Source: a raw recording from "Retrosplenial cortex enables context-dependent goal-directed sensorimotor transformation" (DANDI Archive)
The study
Thirsty head-fixed mice learn to lick for water within 1 s of a 3 ms deflection of one whisker, but only while one of two background noises plays (they alternate every 20 trials). Licking after a 10 ms tone is always rewarded. The study asks how context changes the flow of cortical activity from sensation to movement.

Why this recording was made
It is one of many task sessions, not chosen for what it shows. The left dorsal cortex of an awake male mouse is imaged through the cleared skull; jRGECO1a (line inferred) is brighter when neuronal population calcium rises. One panel shows dF/F, black -2.0% to white +11.2%, minus each pixel's 25th percentile in the clip. Anterior is right, lateral up, midline along the bottom; the top right corner is outside the brain. Pixels 27.8 µm; 200 frames, 0.15 s each (15 raw frames averaged), 0 to 29.85 s. Brown noise, whisker rewarded: whisker deflection 2.9 s, first lick about 3.2 s, water; no-stimulus trials 16.4 and 26.8 s, no lick response. Other movements are not listed. Single cells are not resolved; blood volume and motion are uncorrected.

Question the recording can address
Where and when does cortical brightness change, if at all, around the whisker deflection, licking and no-stimulus trials?

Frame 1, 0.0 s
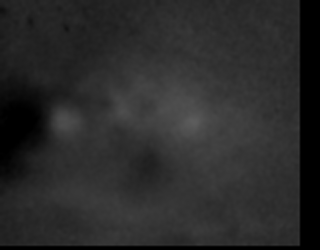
The left dorsal cortex of an awake, thirsty mouse is near its baseline, with patchy ongoing activity before any listed stimulus. Excitatory and inhibitory neurons form linked sensory, association and motor maps here, and jRGECO1a pools calcium from many cell bodies and neurites, following spiking and synaptic drive with a lag of tens to hundreds of milliseconds.

From other work, a whisker deflection reaches contralateral barrel cortex through brainstem and thalamus within about 10 ms, then whisker motor cortex. Licking engages more anterior and lateral motor areas, and reward and body movement recruit much of the dorsal cortex. Brown noise makes the whisker cue worth acting on, so this trial tests how a brief touch becomes a lick. One trial cannot show the effect of context.

Most areas now sit just above their own low reference. Modest foci, perhaps 2 to 3%, stand out in central cortex, probably within somatosensory territory, and beside a posterior patch, probably visual cortex, that lies at or below -2%. A weaker dip lies nearer the midline. This mosaic suggests that regions fluctuate separately, perhaps with posture, whisking or arousal, though uncorrected blood volume could contribute, especially to the dips.

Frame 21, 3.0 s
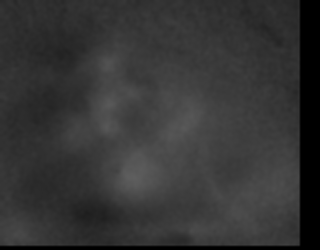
The whisker touch has reached cortex. Barrel cortex (whisker S1) and secondary whisker cortex (S2) brighten together as two small foci, each gaining about 2% within one 0.15 s step, in an average covering roughly 0.1 to 0.25 s after the deflection. Paired S1 and S2 foci are what a single-whisker deflection evokes in other work (PMC8285666), so this is probably the sensory response, sharper than any earlier step here. The two foci make up most of the chain in lateral cortex. Their final level, about 2 to 2.5%, is no higher than barrel cortex reached spontaneously at 2.3 s; the touch shows in the sudden, paired step from a dip near 0%. Most other cortex gains only about 1%, and the average ends before the first lick.

Before that, cortical areas activated in turn. Medial cortex, probably limb or trunk sensorimotor territory, brightened at about 0.5 s, fell back while more lateral patches were active, then rose again to about 4% at 2.3 to 2.6 s, with retrosplenial cortex. That rise preceded the deflection, so an unlisted limb or posture movement, or an arousal change, is a plausible driver. A weaker medial focus near 2.6% remains.

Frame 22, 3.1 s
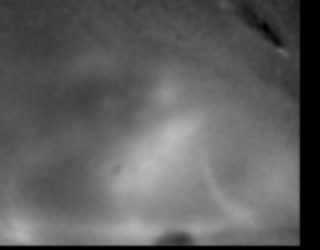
Sensorimotor cortex switches abruptly to broad, strong activation as the touch is turned into a lick. Within one 0.15 s step, an oblique band from medial cortex, probably limb and trunk sensorimotor territory, toward its anterolateral end, probably forelimb cortex, rises from about 2 to 3% to 7 or 8%. Tongue and jaw sensory and motor cortex gain about 3%, as do anterolateral and whisker motor cortex. This exceeds the spontaneous swings seen earlier.

Barrel cortex hardly changes (2.3 to 2.6%) and secondary whisker cortex gains about 1%, so the wave is not a growing whisker-touch response. Motor preparation, licking, arousal and body movement probably dominate, but this average straddles the first lick at about 3.2 s, so command and feedback cannot be separated.

The midline strip jumps by about 5%, most strongly posteriorly, together with a thin curved line that probably follows a vessel. Retrosplenial cortex may take part, but in a calcium-insensitive mouse of the same study the midline and similar vessels jumped by about 3% in one step without any calcium signal. The medial and lateral cortical rises are several times larger than that animal's, so calcium probably dominates there. Paired dark and bright edges at the anterolateral margin suggest brain motion.

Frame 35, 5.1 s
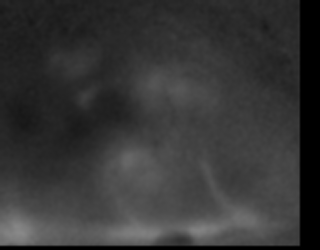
Sensorimotor cortex passes its peak and quiets within about two seconds, its areas following different time courses. Tongue and jaw sensory and motor cortex peak first, near 6 to 7% at 3.3 s, fitting the start of licking, with a separate bright focus just beside tongue and jaw sensory cortex. At 3.5 s the oblique band reaches roughly 10%. By 3.8 s activity has contracted to a round medial focus, probably hindlimb or trunk, while the midline strip exceeds 11%. The medial focus falls to about 5% at 4.2 s, rebounds to about 7% at 4.5 s, and fades. Barrel cortex stays near 2% until 4.1 s, well below its neighbours, then sinks.

Such separate timing argues against one uniform signal; licking, swallowing and postural or limb movements during reward are plausible drivers. The midline, still at 11% when the medial focus has halved, is the least secure as a neuronal signal, because the vessel-like curved line stays bright with it and blood or tissue movement could lift both.

Now most cortex is near 1%, with residual medial, lateral and midline activity, and barrel and posterior cortex slightly negative. The anterolateral edges have vanished, suggesting the brain has settled, yet the vessel line remains.

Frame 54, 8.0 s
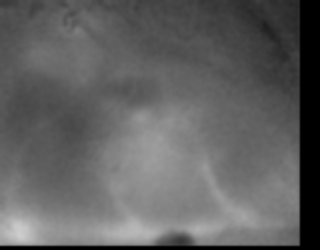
Sensorimotor cortex goes quiet and then launches another large activation with no listed stimulus, so such waves do not need the whisker touch. At 5.9 s most areas are near 0%, and a posterior, probably visual, strip dips briefly to about -2%. Weak posterolateral foci follow at 6.6 s. From 6.8 s a medial domain, probably hindlimb or trunk cortex, rises first as a ring and then as a round patch of about 4% at 7.0 to 7.2 s, the midline joining only at 7.2 s. The signal then spreads, with a focus between secondary whisker and auditory cortex by 7.8 s. Now the medial domain is near 6%, the posterior midline exceeds 8%, and most other areas reach 2 to 5%; posterior cortex and part of the barrel field lag.

This local-then-global order suggests a limb or postural movement, with arousal recruiting wider cortex. The posterior midline may include retrosplenial activity, but the vessel line brightens with it, so blood or tissue movement probably adds. That line turns dark at 7.0 s and bright now, while the anterolateral edge does the reverse, so brain motion contributes there.

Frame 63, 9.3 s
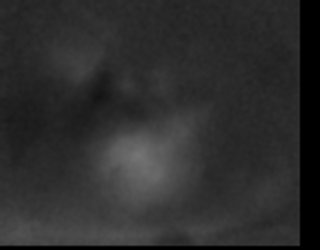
Limb or trunk sensorimotor cortex takes over as the broad wave ebbs, so the sequence becomes local, global, then local again. The medial domain climbs from about 6% at 8.0 s to the display ceiling, at least 11%, by 8.4 s, matching or exceeding the activation of this same domain around licking. Meanwhile the posterior midline is already losing its bright focus, and a patch between secondary whisker and auditory cortex rises to about 5%. Tongue and jaw cortex reaches only about 4%, compared with 6 to 7% at the first licks, so this wave looks more like limb or trunk movement than licking.

By 8.9 to 9.0 s a narrower arm reaches anterolaterally from the medial core, perhaps into forelimb territory, while surrounding cortex fades. A further limb or postural movement could cause this, but no movement trace confirms it.

Now the core is down to about 4%, most cortex is near 0%, and barrel cortex, which had reached almost 4%, is already slightly negative. Falling neuronal drive and calcium clearance probably explain most of this; a delayed rise in blood volume, absorbing light, could deepen the field-wide drop.

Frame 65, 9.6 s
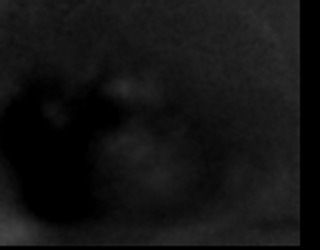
Posterior cortex, probably visual and neighbouring association areas, now drops into a low-activity state as the limb or trunk domain loses its remaining signal. Barrel cortex goes first, reaching about -1.5% at 9.4 s while the medial core is still positive; within the next 0.15 s most of posterior and posteromedial cortex reaches or nears the -2% display floor, about 40% of the imaged field lies below -1%, and the medial core ends near or below 0%.

Lateral and anterior cortex falls only to about -1%, so this is not a uniform dimming. Small foci inside the barrel field's anterolateral part barely change but stand out as neighbouring tissue dims. The posterior midline stays near 1 to 2%, though blood signal may hold it up. Shared loss of synaptic drive, perhaps a local down state or a shift in arousal as movement ends, is plausible, with calcium clearance limiting how fast the signal falls. Rising blood volume could deepen the dip but is probably too patchy and slow to produce this step alone. Active inhibition cannot be inferred.

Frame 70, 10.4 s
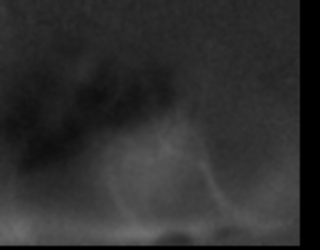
Posterior cortex climbs out of its low state in pieces over nearly a second, and medial sensorimotor cortex begins another activation with no listed stimulus before the lateral part has recovered. Posteromedial cortex recovers first, from about -2% at 9.6 s to about +1% now. A band running from visual into barrel cortex stays low much longer: it is still near -1.5% at 10.2 s and about -0.7 to -0.9% now. The area at the very floor shrinks quickly after 9.8 s, but a quarter of the imaged field is still below -1% at 10.1 s. The small foci in the barrel field last until about 10.2 s. Regionally separate recovery fits loss and return of synaptic drive better than one slow blood-volume change.

The limb or trunk domain starts near -1%, rises at 10.2 s and now reaches roughly 2 to 3%, joined by anterior medial cortex and by the midline at about 3%. Recruitment is mainly medial. A new limb or postural movement is plausible, but thin vessel-like lines appear at 10.1 s, just before the rise, and brighten with it, so vascular change or brain motion may inflate the midline signal.

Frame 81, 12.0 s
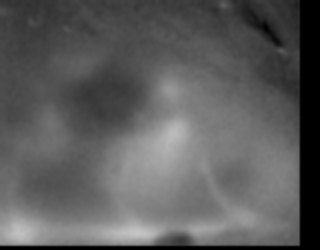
Sensorimotor cortex activates in two separate bursts with no listed stimulus, and the second closely repeats the pattern seen at the first licks. First the rise begun at 10.4 s fails to build: limb or trunk cortex sinks to about 0.5% by 10.9 to 11.1 s, while a posterior, probably visual, patch rises to about 2%. At 11.25 s the midline jumps to about 6%, with limb cortex climbing to about 5% one step later; both fall by 11.7 s, when barrel cortex is slightly negative, and rebound.

In the second burst the oblique band peaks near 7% at its anterolateral end, and the focus beside tongue and jaw sensory cortex, which reaches about 5%, lights up again. Anterior cortex reaches about 4%, yet barrel cortex stays near 1%. This map is nearly the one at 3.5 s (spatial correlation 0.96), and the dark anterolateral edge that marked brain motion at licking returns too. Unlisted licking or jaw movement is therefore a good guess, though no lick trace covers this time.

The vessel lines persisted while medial cortex was quiet, so they do not simply track its activity.

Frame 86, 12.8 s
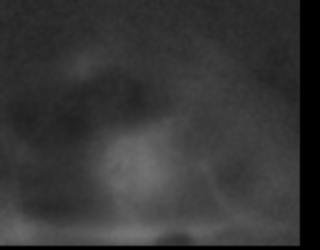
Sensorimotor cortex ends its second burst region by region, with posterior cortex dropping out early and limb or trunk cortex last. At 12.2 s activity is still widespread, with small rises in the posterior, probably visual, patch and in the patch between secondary whisker and auditory cortex. At 12.3 s posterior cortex falls from about 3.5 to 4% to about 1%, with a core near 0%, the posterior midline drops from about 8 to 5%, and the oblique band loses less, staying near 5%.

The band's anterolateral end and the focus beside tongue and jaw cortex fade by 12.4 s, leaving a rounder medial domain that rallies slightly to 5.6% and then sinks to about 4% now. Barrel cortex is near 0% by 12.4 s; the patch lateral to it, near secondary whisker cortex, outlasts it.

This repeats the global-then-local ending near 9 s, with a shallower posterior low. A sudden loss of synaptic drive as a movement ends is plausible: jRGECO1a can fall by half in 0.11 to 0.18 s in some transgenic lines (PMC6181368), so one step can carry such a drop. The whole field dims by about 1.6% in that step while the anterolateral edge weakens, so settling brain motion probably contributes.

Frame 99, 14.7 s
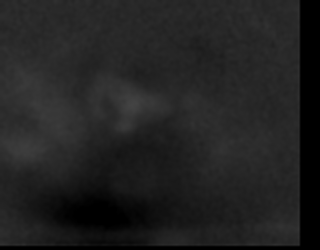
Cortex leaves its movement-like pattern and enters a run of brief local low-activity states that return every half second or so. The limb or trunk domain has lost its distinct peak by 13.1 s, as the posterior, probably visual, patch rises to about 3% and activity spreads modestly through posterior cortex.

Within one step at 13.65 s, visual and posteromedial cortex fall together to about -2%. Both partly recover by 13.9 to 14.0 s, then drop to the floor again at 14.1 s. Visual cortex stays there until 14.4 s and is back near 0.5% now, while posteromedial and retrosplenial cortex, above zero at 14.25 to 14.4 s, sinks a third time. A shallower dip, to about -1.3%, crosses tongue and jaw cortex at 14.4 s. Small foci in or beside barrel cortex remain near 1 to 2%.

Such quick, shifting dips fit local down states; in other work up and down states occur in quiet wakefulness (PMC5444901). Delayed blood volume could prolong the visual dip, but the repeated reversals look too fast and too patchy for it.

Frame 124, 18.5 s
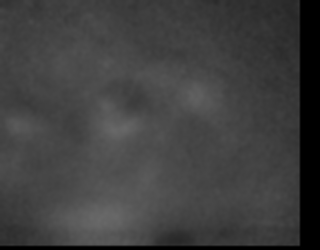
Cortex passes through the first no-stimulus trial in a low, regionally shifting state, and only afterwards rises broadly. The posteromedial dip is gone by 15.3 s, when a new dip lies between barrel and tongue and jaw cortex. Limb or trunk cortex then activates alone for about 0.3 s, reaching 3% at 15.6 s, and is quiet again by 15.9 s. The posterior, probably visual, patch swings from about 2.7% at 16.2 s to the -2% floor by 16.7 s and stays low past 17.2 s. Its fall begins in the frame that straddles the 16.4 s trial start, and this patch dipped the same way near 14 s, so a spontaneous local down state is likelier than a task response. Throughout the 1 s response window no region exceeds about 2%, far from the wave around licking.

By 17.9 s foci around the barrel field reach about 2.5% around a dimmer centre, while visual cortex recovers. Most cortex now sits near 1 to 2%, and posteromedial cortex and a focus near tongue and jaw sensory cortex reach about 3%. Whisking followed by rising arousal is one guess; falling blood volume could add to the uniform part.

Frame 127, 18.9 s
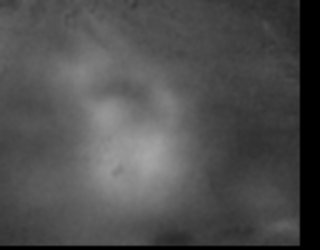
Limb and trunk sensorimotor cortex ignites again, about 2.4 s after the no-stimulus trial and well outside its 1 s response window, so this looks like another internally or movement-driven wave. The slight broad rise at 18.5 s was not its beginning: by 18.6 s posteromedial cortex and the anterior focus have faded, and a posterior strip has dipped toward 0%. The medial domain then climbs from about 1 to 2% to roughly 4 to 5% at 18.8 s and 6 to 7% now.

Neighbouring foci rise with it, reaching about 4 to 6% around a central patch that stays near 2 to 3%; they may include barrel and forelimb cortex, with the patch a map region not engaged. Most anterior cortex and the midline stay near 1 to 2%, unlike around licking, apart from a small anterior midline focus.

A limb or postural movement is plausible. Fine lateral texture and a small dark mark in the medial domain, probably a vessel, appear at 18.8 s, suggesting concurrent brain motion.

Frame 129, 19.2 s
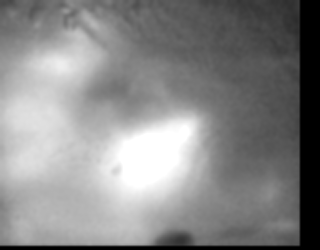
Limb and trunk sensorimotor cortex drives to its strongest state as posterior cortex is recruited almost at once, repeating the local-then-wide order seen near 8 s. The medial domain climbs from 6 to 7% to about 9% at 19.1 s, then passes the 11.2% display ceiling now, extending anterolaterally, probably into forelimb cortex.

Posterior, probably visual and association, cortex jumps from about 2% to 7% in a single 0.15 s step, then reaches about 9%, as does a focus near secondary whisker and auditory cortex. Barrel cortex rises more modestly to about 6%, with a patch at its anterolateral side near 4%. Anterior cortex stays near 2% at 19.1 s but doubles to about 3 to 5% now, together with the midline, so the order is limb, then posterior, then anterior. Unlike around licking, posterior recruitment far exceeds anterior, and the map differs strongly from the lick map (spatial correlation 0.3).

Limb or postural movement with rising arousal is plausible; in other work, locomotion and arousal increase visual cortical activity. The posterior step is several times larger than any in a calcium-insensitive mouse of the same study, so blood or motion alone is unlikely. Sharper posterolateral vessel edges suggest some brain motion.

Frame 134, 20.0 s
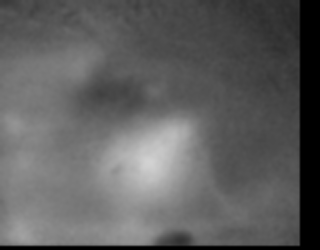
Posterior cortex withdraws from the wave while limb and trunk cortex holds on, a third wide-then-local ending after those near 9 and 12.8 s. Posterior, probably visual and association, cortex slides from about 9% to 4.5% over 0.75 s, and the posterolateral focus melts into it. The medial domain stays at or near the display ceiling until 19.5 s, which hides the start of its own fall, but from 19.5 to 19.8 s its forelimb end hardly changes (9.4 to 9.2%) while posterior cortex loses about a fifth. The domain then narrows to a core near 8 to 9%. Continued limb or postural drive after a brief arousal-related recruitment would fit, but no movement trace tests this.

The posterior decline is gradual, unlike the abrupt drops at 9.6 and 12.3 s. jRGECO1a clears with half-times of 0.11 to 0.18 s in some transgenic lines (PMC6181368), so firing itself probably tapered; rising blood volume may add.

The low patch beside barrel cortex sinks from about 4% to 1 to 2% and widens over the barrel field as neighbouring foci fade. Somatosensory cortex there is losing drive, though active suppression cannot be inferred.

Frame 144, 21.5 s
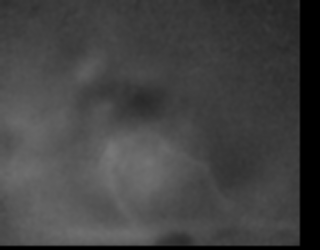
Limb and trunk sensorimotor cortex sustains its activity for about another second while redistributing it internally, then quiets quickly. The anterolateral arm merges into a rounder domain by 20.3 s, near 9%. By 20.7 s the strongest signal forms an arch along the lateral rim, near 7%, around a dimmer centre; by 21.0 s the centre leads again. This domain probably holds several body-part representations, so successive limb or trunk movements could shift drive among them. It halves from about 7% at 21.1 s to 3 to 4% now, plausibly reduced firing followed by calcium clearance.

The central patch recovers to about 2 to 3% by 20.3 to 20.4 s, then drops near 0% and shifts anteriorly. My earlier reading of a map region left unengaged is therefore too static; a moving local low state fits better.

The midline dims by 20.7 s, then reaches about 5% at 21.1 s. Vessel lines reappear alongside, so motion or blood changes may inflate that rise.

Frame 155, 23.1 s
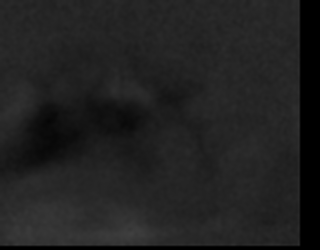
Sensorimotor cortex makes one last brief rally, then the wave gives way to the shifting local low states seen near 14 s. Limb or trunk cortex falls to about 2% by 21.8 s, rebounds to roughly 4% at 21.9 to 22.1 s, and then declines to near 0% now. The posterior midline spikes with it to about 7% at 21.9 s and is back to 5% one step later; retrosplenial cortex may take part, but vessel lines are present too, so blood or tissue movement may inflate it. A final limb or postural movement is plausible.

The central patch that had been low, between barrel and tongue and jaw cortex, then fires transiently, nearly 3% at 22.8 s, and is nearly gone by 23.1 s. The same tissue can be silent and then active, which supports my moving-low-state reading; whisking or facial movement could drive it.

Posterior cortex, probably visual and association, drops from about 1.3% to about -0.6% on average in the last 0.3 s, with a core near -1.5%, joined by a second dip in barrel cortex. Loss of ongoing synaptic drive fits better than slow blood volume, because the dips are so local.

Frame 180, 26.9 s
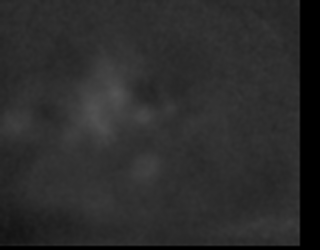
Posterior cortex, probably visual, flips from a low state into a regional burst as sensorimotor cortex drops out, and the leading activity then passes to somatosensory cortex. By 23.4 s limb, forelimb, tongue and jaw, and retrosplenial cortex have all sunk to between -1.5 and -2%, while visual cortex is already rising; it reaches about 4% by 23.7 s, with a sharp anterior edge against the low. Limb cortex stays below zero through this burst. A local up state or an eye movement could cause it, but neither was measured.

The burst breaks into weaker foci by 24.3 to 24.6 s. A shallower low spreads through barrel, lateral and anterior cortex at 24.9 s. Foci in or near barrel cortex then reach about 2% just after retrosplenial midline cortex drops to the floor at 25.5 s, and with tongue and jaw sensory cortex reach about 3.5% at 26.1 to 26.3 s amid a modest wide rise. Whisking, facial movement or arousal is plausible.

That rise precedes the 26.8 s no-stimulus trial and is already fading now, so the trial did not cause it. A small medial focus near 1 to 2% remains, with no wave like that around licking, though this frame is too early to exclude a later response.

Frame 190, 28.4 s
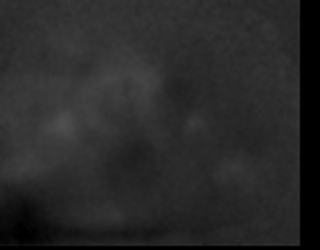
Lateral and posterior cortex produces a brief wave that leaves limb and trunk cortex out, the reverse of the earlier large waves. A wide low comes first: by 27.2 s foci in barrel cortex stand alone while medial and anterior tissue falls to about -0.5 to -1%. From 27.4 to 27.6 s activity forms a chain from barrel cortex to a domain at tongue and jaw sensory cortex. Posterior, probably visual and association, cortex joins by 27.9 s near 3%, and the tongue and jaw domain peaks at about 3.5% at 28.1 s, as the barrel foci break up around dim spots.

Whisking, jaw or facial movement without much limb drive is plausible. The wave starts inside the no-stimulus trial's response window, but with no cue and no lick response, coincidence is likely; no area exceeds about 3.5%, much weaker than the licking wave.

Now the tongue and jaw signal has fallen to near 0% within about 0.3 s. That is quick but within reach of jRGECO1a if firing stops, since its half-decay is 0.11 to 0.18 s in some transgenic lines (PMC6181368). The posterior midline sinks to nearly -2%, which could be another local low or a vascular change.

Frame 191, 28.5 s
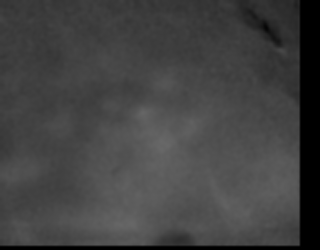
Medial and anterior cortex switch on together within one 0.15 s step, probably the start of a movement- or arousal-linked wave. Limb or trunk cortex rises from about -0.3% to nearly 3%, anterior motor areas gain about 2%, and the posterior midline jumps from nearly -2% to about 2%. Recruitment is graded: far lateral cortex gains under 1% and barrel cortex about 1%, so they lose their lead over neighbouring tissue. A small midline patch lags.

Unlike the waves near 8 and 19 s, no strong local medial peak leads this one. A sudden body or orofacial movement with shared arousal input is plausible. The dark anterolateral edge and vessel line return, as around licking and at 12.0 s, so brain motion probably accompanies the rise. In a calcium-insensitive mouse of the same study the midline could jump by 3% in one step, so the midline part here may be blood or movement; the limb and anterior rises are two to three times that animal's largest steps there, so calcium probably contributes. This comes about 1.7 s after the no-stimulus trial began, outside its response window, so a task response is unlikely.

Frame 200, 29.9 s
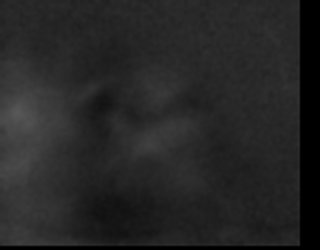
Sensorimotor cortex resolves the diffuse rise of 28.5 s into separate domains, which then drop out in sequence. By 28.7 to 28.8 s limb or trunk cortex, a posterior focus, the posterior midline and an anterolateral arc from tongue and jaw sensory cortex into motor cortex each reach about 4 to 6%. With the anterolateral edge dark again, this resembles the first licks in weaker form, so unlisted licking or jaw movement is plausible. The arc is mostly gone by 29.1 s, as the medial domain rounds up to about 4.5%. Posterior, probably visual, cortex then rallies to about 6% at 29.3 s before most areas fade to near 0%. The edge fades with the arc, so brain motion may contribute there.

The barrel field falls to about -1.4% by 29.1 s as a sharply bounded patch while its neighbours are active, so this is a local loss of drive, though inhibition cannot be excluded.

Waves recur here without a listed stimulus. The rise around licking was large and had the strongest midline signal, part of which may be vascular. The touch itself left only a brief paired step of about 2% in barrel and secondary whisker cortex, just before that rise.

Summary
Dorsal cortex works here as a mosaic of sensory, association and motor areas that switch between local fluctuations, local lows and wide waves. jRGECO1a reports their pooled calcium. Patchy activity and a medial rise (2.3 to 2.6 s) preceded the touch. At 3.0 s barrel cortex (whisker S1) and secondary whisker cortex (S2) stepped up together by about 2%. From 3.1 s limb, tongue and jaw, motor and midline areas activated strongly while barrel cortex stayed near 2%; most areas quieted by 5 to 6 s.

Further waves came without a listed stimulus: near 7 to 9 s and 18.8 to 21.5 s, when probable limb or trunk cortex led and reached the display ceiling; in bursts at 11.2 to 12.8 s; and after 28.5 s. Between them, posterior and central areas fell to near or below -2% for fractions of a second, as at 9.6, 13.7 to 14.7 and 23.4 s. Unlisted movements and arousal probably drive many waves, and passing losses of synaptic drive probably cause the lows. The midline signal is partly uncertain: it brightens with vessel lines, and in a calcium-insensitive mouse of the same study the midline jumped by about 3% in one step.

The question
Largely answered for where and when. Within about 0.1 to 0.25 s of the deflection, the whisker S1 and S2 positions brightened together by about 2%, the largest single step of barrel cortex in the recording. Similar foci followed the deflection in other lick trials, including one from this mouse, but not in the calcium-insensitive mouse or in a no-lick trial. Paired S1 and S2 responses are known from other work (PMC8285666). One 0.15 s step later, in the average containing the first lick, limb, tongue and jaw, motor and midline areas rose by 3 to 6%; tongue and jaw cortex peaked at 3.3 s, the limb band near 3.5 s and the midline, above 11%, at 3.6 to 4.2 s. Motor command, licking, reward and other movement cannot be separated there. After the 16.4 s no-stimulus trial no area exceeded about 2% within 1 s. After 26.8 s an earlier rise was fading, and a weak lateral and posterior wave (27.4 to 28.1 s, at most 3.5%) was probably coincidental. With one rewarded touch in one context, the movie cannot test context.

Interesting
1. The burst at 12.0 s, with no listed stimulus, reproduced the lick map (spatial correlation 0.96 with 3.5 s), including tongue and jaw cortex and the brain-motion edge, whereas the stronger 19.2 s wave did not (0.3). Unlisted licking or jaw movement may explain it. Sure of the resemblance, unsure of the cause; the lick sensor and face video would test it.

2. Posterior cortex, and the barrel field, repeatedly entered brief, sharply local lows while neighbours stayed active (14.1, 16.7, 29.1 s). These could be local down states or inhibition. Fairly sure they are local; the mechanism is open. Haemodynamic correction with unit recordings inside the patch would separate neuronal silence from blood changes, and interneuron recordings would test inhibition.

3. Several large waves ended wide-then-local: posterior cortex withdrew early and probable limb or trunk cortex last (9.3, 12.8, 20.0 s). Arousal-related input may end before limb drive does. Moderately sure of the order, though the display ceiling hides the 19.2 s limb peak. Video of limbs, face and pupil, aligned to many waves, would test it.

